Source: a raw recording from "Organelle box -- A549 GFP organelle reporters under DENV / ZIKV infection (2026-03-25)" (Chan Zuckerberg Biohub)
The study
Live A549 human lung adenocarcinoma cells, each well carrying one GFP-tagged organelle marker, were imaged in 3D every 6 h on a spinning-disk confocal under four conditions: two uninfected wells, Dengue virus and Zika virus. The collection allows organelle appearance to be compared between infected and uninfected wells.

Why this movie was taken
It is one uninfected control field (well B2) of the H2BC21 set, which has 16 uninfected, 9 Dengue and 9 Zika fields. Nobody selected it for its content. Left: GFP-tagged H2BC21, marking chromatin, as a maximum projection that may not span the cells' whole depth; gamma 0.7, fixed contrast, and the brightest parts can saturate. Right: label-free phase of the same field, one plane only, reconstructed from brightfield. There is no infection-reporting channel; machine-predicted channels are not shown. Scale 0.353 µm per pixel. Only 4 frames, at 0, 6, 12 and 18 h after the first frame; cells can move, divide or detach unseen between them. No virus was added to this well. Bleaching, drift and focus are uncorrected. Fields of one well may overlap and are not independent replicates.

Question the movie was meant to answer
Without virus, what do the number, position, shape and chromatin texture of nuclei, and the cells seen in phase, look like over 18 h, and does anything change?

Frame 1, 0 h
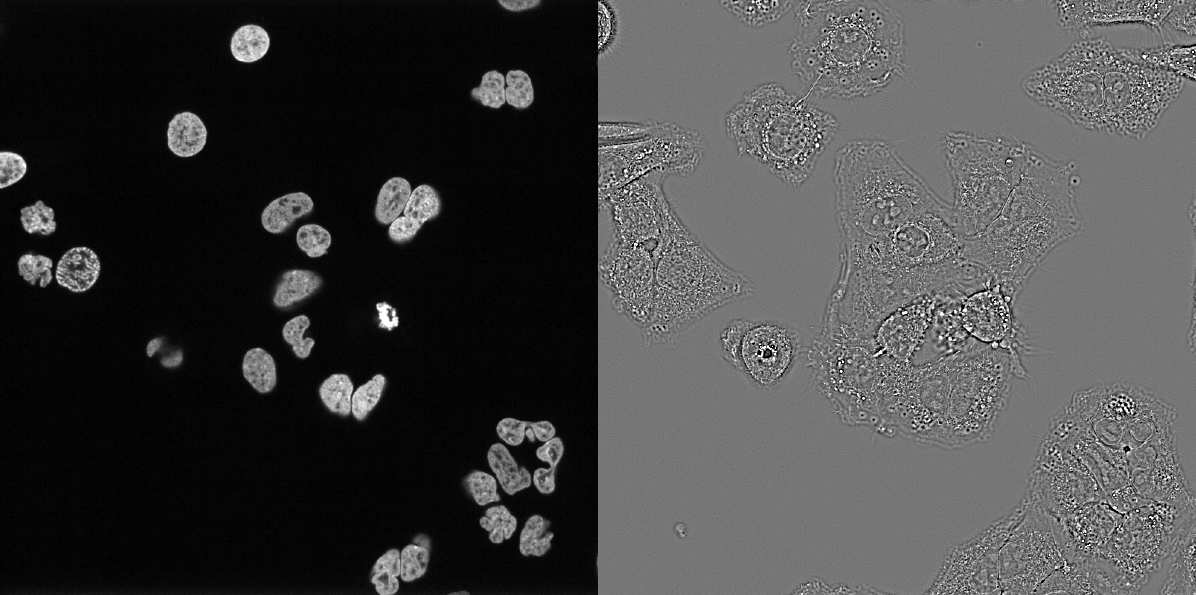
These are A549 cells, an epithelial line from lung adenocarcinoma, growing as flat islands with open substrate between them. H2BC21 is a core histone H2B that is wrapped into nucleosomes, so its GFP tag reports where chromatin lies and how tightly it is packed. In interphase the chromatin is loose and leaves dark gaps, the larger of which are probably nucleoli; before division it condenses into chromosomes. With no virus present, this field shows how much nuclei vary and change on their own over 18 h, the baseline for judging Dengue and Zika wells.

The population is alive and cycling at the start, and covers about half of the substrate. Most of the roughly thirty nuclei have the fine, mottled chromatin of interphase, and phase shows spread, granular cells with thin margins. One cell in the central island is in mitosis: its H2B is compacted into a small, intensely bright, ragged ring, consistent with prometaphase or a tilted metaphase plate, and it has rounded up in phase. A nucleus in the left-hand island has coarse, thread-like clumps, possibly prophase. Several nuclei are already lobed, notched or C-shaped, and in the lower-right island two are drawn out into lobes joined by thin chromatin necks, one with a small chromatin body beside its neck, so irregular shape alone cannot signify infection. One isolated, rounded cell holds two dim, blurred chromatin masses, perhaps a deformed or out-of-focus nucleus; its fate is unclear.

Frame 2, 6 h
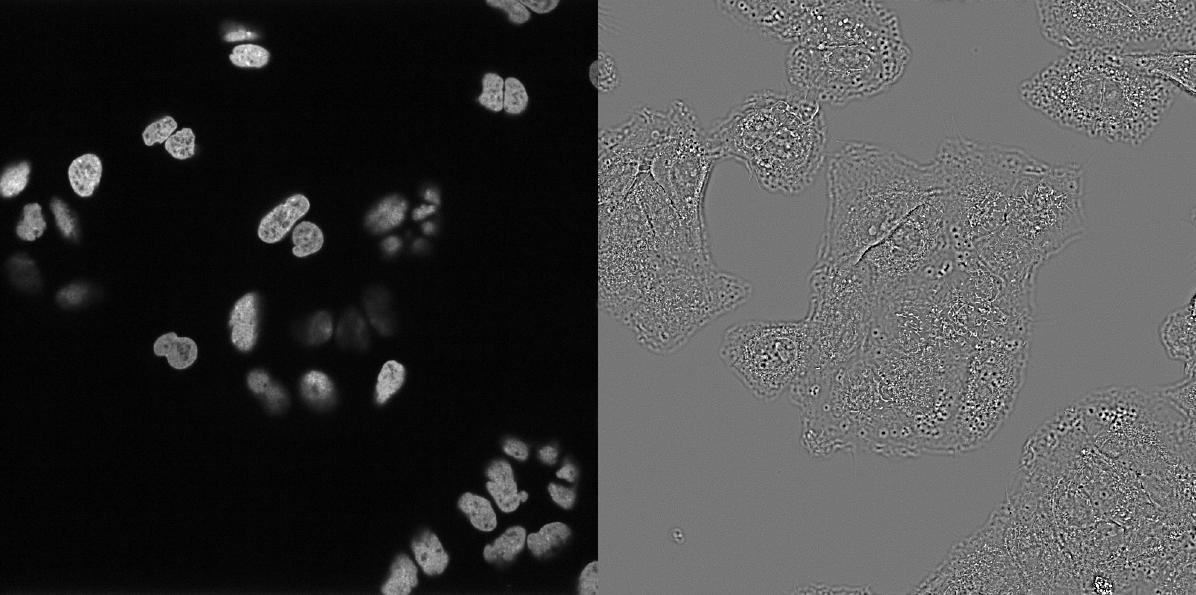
The uninfected population keeps cycling. Two isolated cells that each held one round nucleus now contain pairs of smaller, closely apposed interphase nuclei, so each probably completed mitosis between frames; phase does not show whether cytokinesis separated the daughters. The condensed mitotic figure is gone, and that part of the central island has flattened and closed its gap. Its daughters may be among the nuclei there, several of which are dim, more likely from lying out of focus than from losing histone. The possible prophase nucleus has gone too, and the left-hand island holds about two more nuclei, consistent with division or with cells moving in. The whole field now holds roughly thirty-five.

The isolated rounded cell has respread against the central island with a bilobed, finely textured nucleus, so it was not dying. At the island's far side, where three smooth, closely packed nuclei lay at 0 h, one large nucleus remains and about five small, separate chromatin bodies have replaced the other two. Although they are blurred, the bodies are not hypercondensed and the cells remain spread, which favours a faulty, perhaps multipolar, mitosis between frames over apoptosis.

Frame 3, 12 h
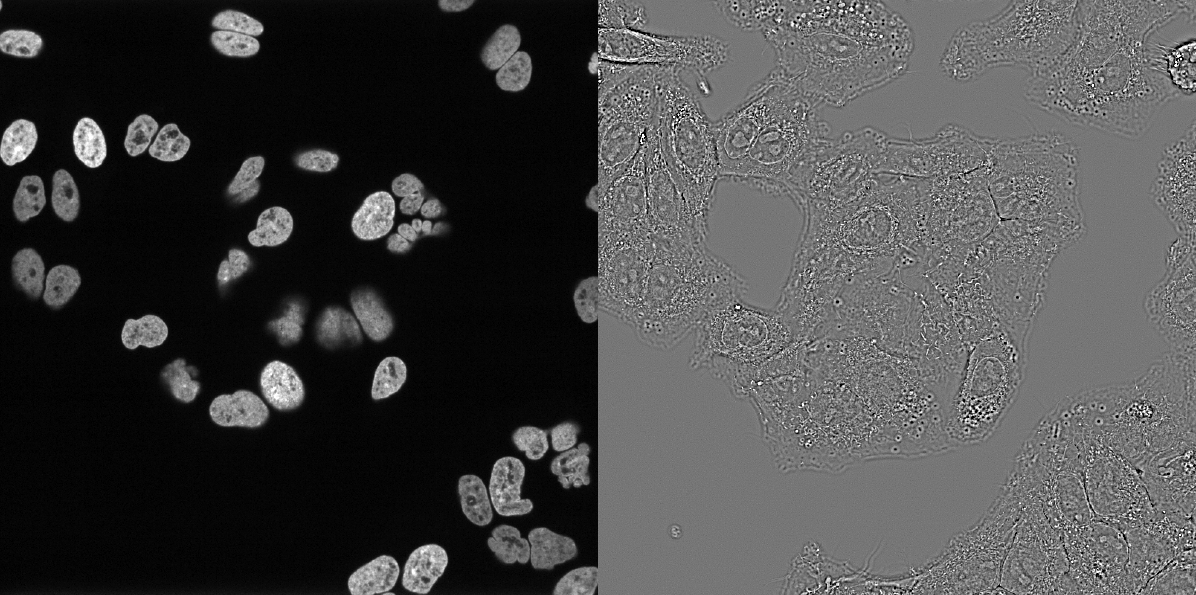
The uninfected population keeps growing and spreading, and one daughter pair appears to be moving through early interphase. The two nuclei beside the left-hand island have enlarged by roughly a third, their crumpled outlines have smoothed, and many small chromatin-free gaps have given way to fewer, larger ones. After mitosis human nucleoli are known to fuse over hours into fewer, larger ones [PMC6879204], so that is probably happening here. Phase shows both nuclei within what looks like one cell outline, suggesting failed or unfinished cytokinesis.

The small chromatin bodies in the central island persist and are now sharply bounded and finely textured. Phase shows cell borders that leave the large nucleus in its own cell and sort the bodies into two more cells, about three in one and five in the other. This looks like a division that split the cytoplasm but scattered the chromosomes into micronuclei, rather than apoptosis. The bilobed nucleus also persists, so unusual shapes can last for hours without virus.

The nuclear count rises modestly, to about forty. A cell spreading in at the upper left edge accounts for one; others may reflect division or better focus, since previously faint left-island nuclei are now clear. Bare substrate has fallen to about a third, and the left and central islands now touch at two places around an enclosed gap. No nucleus fully in view is mitotic. A rounded cell at the right edge, still tethered by thin fibres, could be dividing or detaching.

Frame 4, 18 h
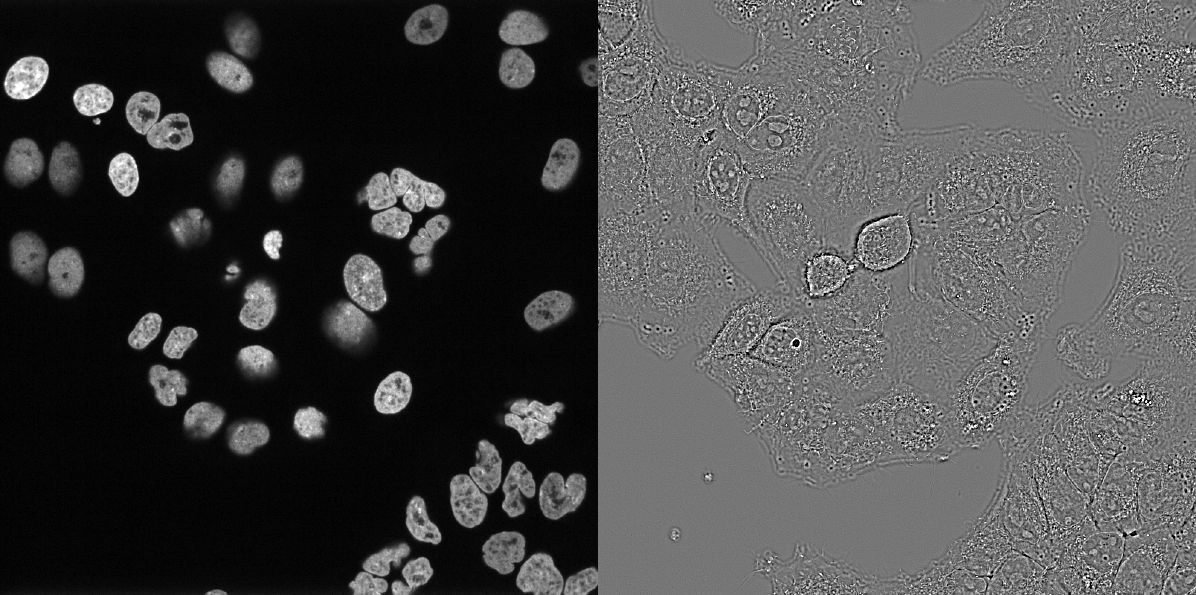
The uninfected cells are still dividing, probably several of them since the last frame, and some divisions look faulty. Along the lower margin of the central island, two very large nuclei of about 240 square micrometres each have given way to about four of 120 to 160. At the lower border, two large nuclei have given way to at least four smaller pieces, some crumpled as nuclei often are just after mitosis. Where the bilobed nucleus lay, two smaller interphase nuclei now sit in adjacent cells with a boundary between them, so that cell probably divided too.

In the central island, two rounded cells of unequal size are joined by a thin bridge, consistent with late cytokinesis. The larger holds a compact, notched chromatin mass and the smaller only a tiny pair of fragments, suggesting badly unequal chromosome segregation, although chromatin in such tall cells may lie outside the projection and cell death is possible.

The pair beside the left island still shares one outline, which strengthens the case for a binucleate cell; its nucleolus-like gaps remain large. A left-island nucleus now has a micronucleus-like body. The two groups of chromatin bodies remain, in fewer, larger lobes, from swelling, fusion or overlap. Their large neighbouring nucleus has been replaced by two smaller ones with a cell border between them, probably another division.

Nuclei now number in the high forties, partly because cells have moved in from the edges. Bare substrate is down to about a fifth, and only a slit remains between the left and central islands. Abnormal nuclei therefore belong to the virus-free baseline.

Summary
H2B packs DNA into nucleosomes, so its GFP tag follows chromatin through the cell cycle: loose and gapped in interphase, condensed in mitosis. At 0 h this uninfected A549 field held about thirty nuclei, mostly in interphase, with one clearly mitotic cell rounded in the central island. By 6 h that figure was gone, and two isolated cells that had each held one nucleus held close pairs, so nuclear division probably occurred unseen; elsewhere two smooth nuclei had been replaced by several small chromatin bodies. By 12 h one pair had enlarged and its small chromatin-free gaps had become fewer and larger, as expected if nucleoli fuse in early interphase, and the chromatin bodies lay in two bordered cells. By 18 h several large nuclei had been replaced by smaller ones, probably through division, and two rounded, bridged cells with compact or fragmentary chromatin suggested a late, unequal division, though death is possible. Nuclei reached the high forties, through division, entry at the edges and better focus in unknown shares. Cells spread until bare substrate fell from about half to about a fifth of the field; the left and central islands touched by 12 h. A minority of lobed nuclei or small chromatin bodies was present throughout.

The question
The movie partly answers it. Without virus, nuclear number rises from about thirty to the high forties, islands spread and merge, and most nuclei in focus keep finely mottled interphase chromatin with dark gaps. Nuclei change position and shape as cells move and divide. Lobed nuclei and one small chromatin body are present from 0 h, with many more bodies from 6 h, so neither alone indicates infection. Another field of this well and one from the second uninfected well also fill in and contain lobed or fragmented nuclei. Phase shows mostly spread, granular cells, with rounding at 0, 12 and 18 h, and no widespread death. Six-hour gaps prevent secure lineages, focus affects brightness and texture, and so few fields cannot establish rates or any difference from infected wells.

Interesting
First, the pair beside the left island shares one apparent outline at 12 and 18 h while its nucleolus-like gaps stay large. It is probably a binucleate cell from failed cytokinesis (moderately sure). A membrane stain, a nucleolar marker and imaging every few minutes would test both parts.

Second, the small chromatin bodies in the central island replace two smooth nuclei between 0 and 6 h, then last to 18 h. At 12 h phase borders sort them into two cells, which suggests a faulty, perhaps multipolar, mitosis whose products survive (fairly sure they persist, moderately sure they lie in two cells, unsure of the cause). In HeLa cells under replication stress, micronuclei likewise form after mitosis and can last up to a cell cycle [PMC2851613]. Lamin and centromere staining, with faster 3D imaging, could separate micronuclei from lobes of one nucleus.

Third, lobed and notched nuclei recur in the lower-right island in every frame, whereas the left-island nuclei, two of them crumpled at 0 h, look mostly smooth by 12 h. The left-island crumpling may have been a passing stage after mitosis; the lasting trait might be clonal or come from local crowding (low confidence). Lineage tracking, DNA content measurement and replating those cells sparsely would distinguish these.

